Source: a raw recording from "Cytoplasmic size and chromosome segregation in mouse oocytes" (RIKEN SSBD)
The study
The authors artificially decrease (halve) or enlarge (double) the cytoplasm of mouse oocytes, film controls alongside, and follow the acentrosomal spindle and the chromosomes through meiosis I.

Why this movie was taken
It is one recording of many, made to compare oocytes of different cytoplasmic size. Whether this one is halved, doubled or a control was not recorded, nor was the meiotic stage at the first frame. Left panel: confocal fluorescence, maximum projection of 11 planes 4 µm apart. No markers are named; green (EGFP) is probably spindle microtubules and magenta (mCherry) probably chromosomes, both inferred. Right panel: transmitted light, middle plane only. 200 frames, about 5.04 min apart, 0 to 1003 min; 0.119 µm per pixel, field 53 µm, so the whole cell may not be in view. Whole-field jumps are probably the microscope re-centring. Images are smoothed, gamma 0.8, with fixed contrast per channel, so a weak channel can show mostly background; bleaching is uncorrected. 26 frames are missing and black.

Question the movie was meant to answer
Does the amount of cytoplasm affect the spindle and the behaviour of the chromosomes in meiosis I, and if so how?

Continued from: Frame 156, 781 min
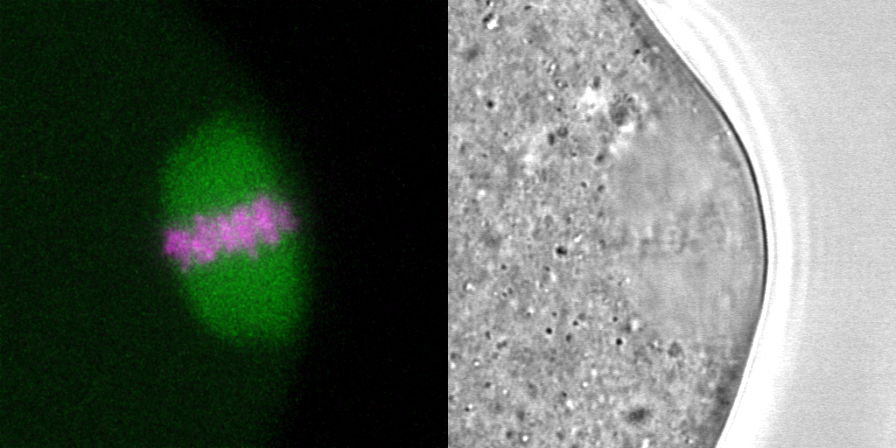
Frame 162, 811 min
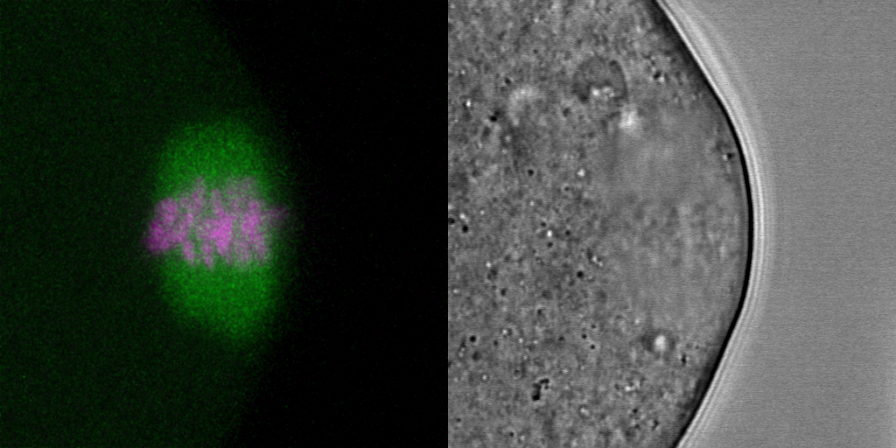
The oocyte is still holding its meiosis II spindle in metaphase beside the cortex, and the spindle has probably begun tilting away from side view again. The plate stays tight until about 791 min, then its projection thickens from roughly 5-6 to 10-11 µm by 811 min, while its width holds near 16-17 µm and the spindle's projected length shortens from about 29 to 26 µm. A 16 µm disc tipped by some 20° would give about this change, so alignment need not have been lost.

Transmitted light supports a rolling cell: the cortex changes focus, and a rounded vesicle-like body near one pole sharpens into view. Its single plane also shows the chromosome row becoming less distinct, however, so some real loosening remains possible.

The dyads form no two sets with a gap between them, arguing against anaphase II and fitting continued arrest. The spindle remains within about 2 µm of the bulging cortex, so that association persists as the spindle's orientation changes.

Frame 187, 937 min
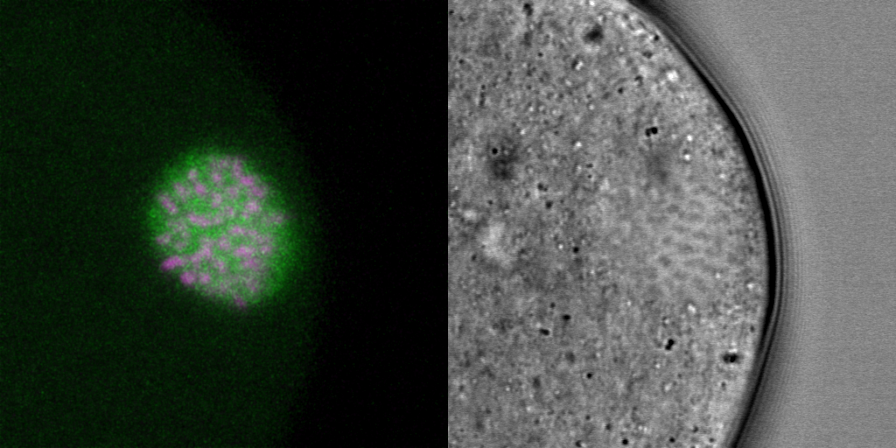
The oocyte is still in probable metaphase II arrest, and its spindle has turned end-on again without losing alignment. The plate's projection opens from about 10 µm to 14 µm by 852 min and becomes a nearly round disc about 15-17 µm across by 897 min, while the spindle shortens in projection to little more than that disc.

At 897 min, transmitted light resolves chromosome-like bodies across nearly the whole disc in one optical plane. That makes the plate genuinely flat, supporting tilt over loosening at 811 min. By 937 min only the cortical part is sharp and microtubules edge past the dyads there, so the plate is leaning slightly.

Roughly 35-40 bodies separate, close to the forty dyads expected from two chromosome sets and about twice the usual twenty. Microtubules fill the gaps between them.

The spindle axis stays roughly parallel to the cortex, a few µm away. The bulge has given way to a smoother arc, with a local radius of roughly 36-44 µm. That is within the range of an unenlarged oocyte, so this stretch of cortex gives no support for extra cytoplasm.

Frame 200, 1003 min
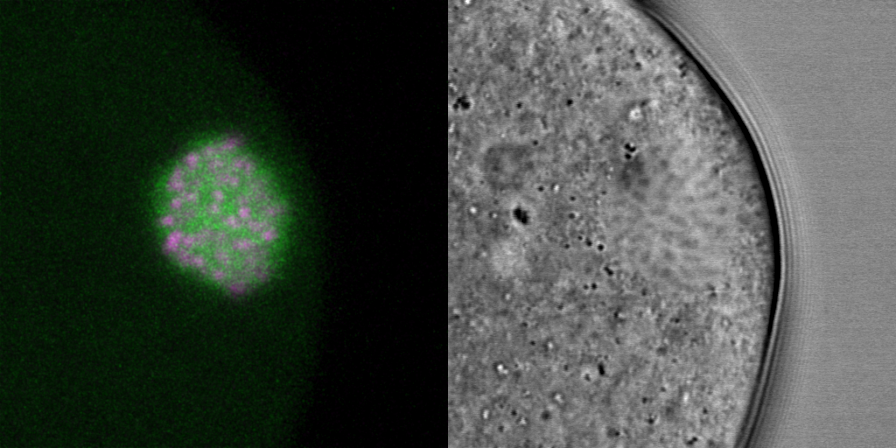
The oocyte ends the recording still in probable metaphase II arrest, with little real change over this last hour. Its dyads stay in one rounded disc with microtubules between them. The disc keeps the same outline and width, and dyads in its middle stay as bright as before, so neither alignment nor condensation has measurably changed. Transmitted light brings more of its inner part into focus than at 937 min, which fits a small rocking of a flat plate.

An end-on view could overlay separating sisters, but the cortex, about 3-4 µm away, stays smooth, with no furrow or second polar body. Arrest has therefore probably lasted more than six hours, consistent with APC/C restraint and no activating calcium signal.

Overall, the shared cytoplasm supported one joint spindle, loose alignment in meiosis I but tight alignment in meiosis II. With two chromosome sets and uncertain volume, this cell alone cannot assign those differences to cytoplasmic size.

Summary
The oocyte builds one meiotic spindle without centriole-bearing centrosomes and uses it for an asymmetric division. It begins with two germinal vesicles in apparently continuous cytoplasm, suggesting fusion. Both break down between 60 and 71 min, fitting a common rise in CDK1 activity. By 101 min both chromosome sets lie in one microtubule mass. It stretches to about 43 µm at 181 min while coming within about 6 µm of the cortex, then becomes a roughly 38 µm ovoid spindle by 227 min. Bivalents gather into a broad equatorial band by 282 min and tighten by about 343 min, but the array loosens again by 459-464 min with little change in spindle length, so not through tilting alone. The spindle itself shortens to about 28 µm.

Homologs separate between 474 and 489 min, probably by separase cleaving arm cohesin. By 489 min the cortex is already furrowed and one set overlies the forming polar body; the waist narrows to about 3 µm by 565 min. Retained chromosomes form no nucleus and have a bipolar meiosis II spindle by 590 min. They gather centrally within about 10-15 min, and a tight plate is confirmed in side view by 766 min. Probable metaphase II arrest lasts until 1003 min, with the spindle near the cortex and changing orientation.

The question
This movie answers the question only partly, as a description. Shared cytoplasm supported a single long spindle (227 min), incomplete-looking alignment (353-464 min), then a rapid split without visible laggards (489 min), although cropping and overlap could hide errors. These features would fit reports that larger oocyte cytoplasm dilutes checkpoint signals and hinders spindle assembly (reviewed in PMC12800424). However, the two nuclei (0 min) and roughly forty dyads (937 min) mean chromosome number probably doubled too; in early mouse embryos, spindle length depends on both cell volume and the nuclear-to-cytoplasmic ratio (PMC4757572). A recording from the same set with one nucleus and about twenty dyads also kept a few bivalents off its plate shortly before anaphase and split about as long after breakdown (near 6.7 h, against 6.7-7.2 h here), so neither feature is specific to this cell. The whole cell is never visible: filling the field at 0 min requires a diameter of at least about 75 µm, but cortical curvature varies too much to show doubling, and two nucleated half-cells remain possible. Cause requires comparison with halved, doubled and control oocytes of known ploidy.

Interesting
1. Two chromosome sets build one spindle (101-227 min). Microtubule assembly zones and organizing centres may merge when nuclei break down close together. I am confident of the joint spindle, less so of the mechanism. Varying nuclear separation, labelling organizing centres and inhibiting kinesin-5 would test it.

2. Anaphase follows a loose chromosome array (464-489 min). The checkpoint may tolerate misalignment, since the oocyte's response to a few misaligned chromosomes is known to be weak in meiosis I (PMC3898714), or attachments may be sound despite position. My confidence is low to moderate. Kinetochore tracking in isotropic stacks, Mad2 and securin reporters, and chromosome counts in both products would distinguish these.

3. The retained chromosomes build a spindle, but the polar body's do not (565-685 min); those chromosomes stay clumped, whereas in the single-nucleus recording the polar body's chromosomes resolved into separate bodies. The polar body may lack organizing centres, spindle factors or CDK1 reactivation, or be degenerating. I am fairly confident of the difference until the polar body leaves the field, not its cause. CDK1 and viability reporters, organizing-centre labels, and cytoplasm injection into polar bodies would test this.

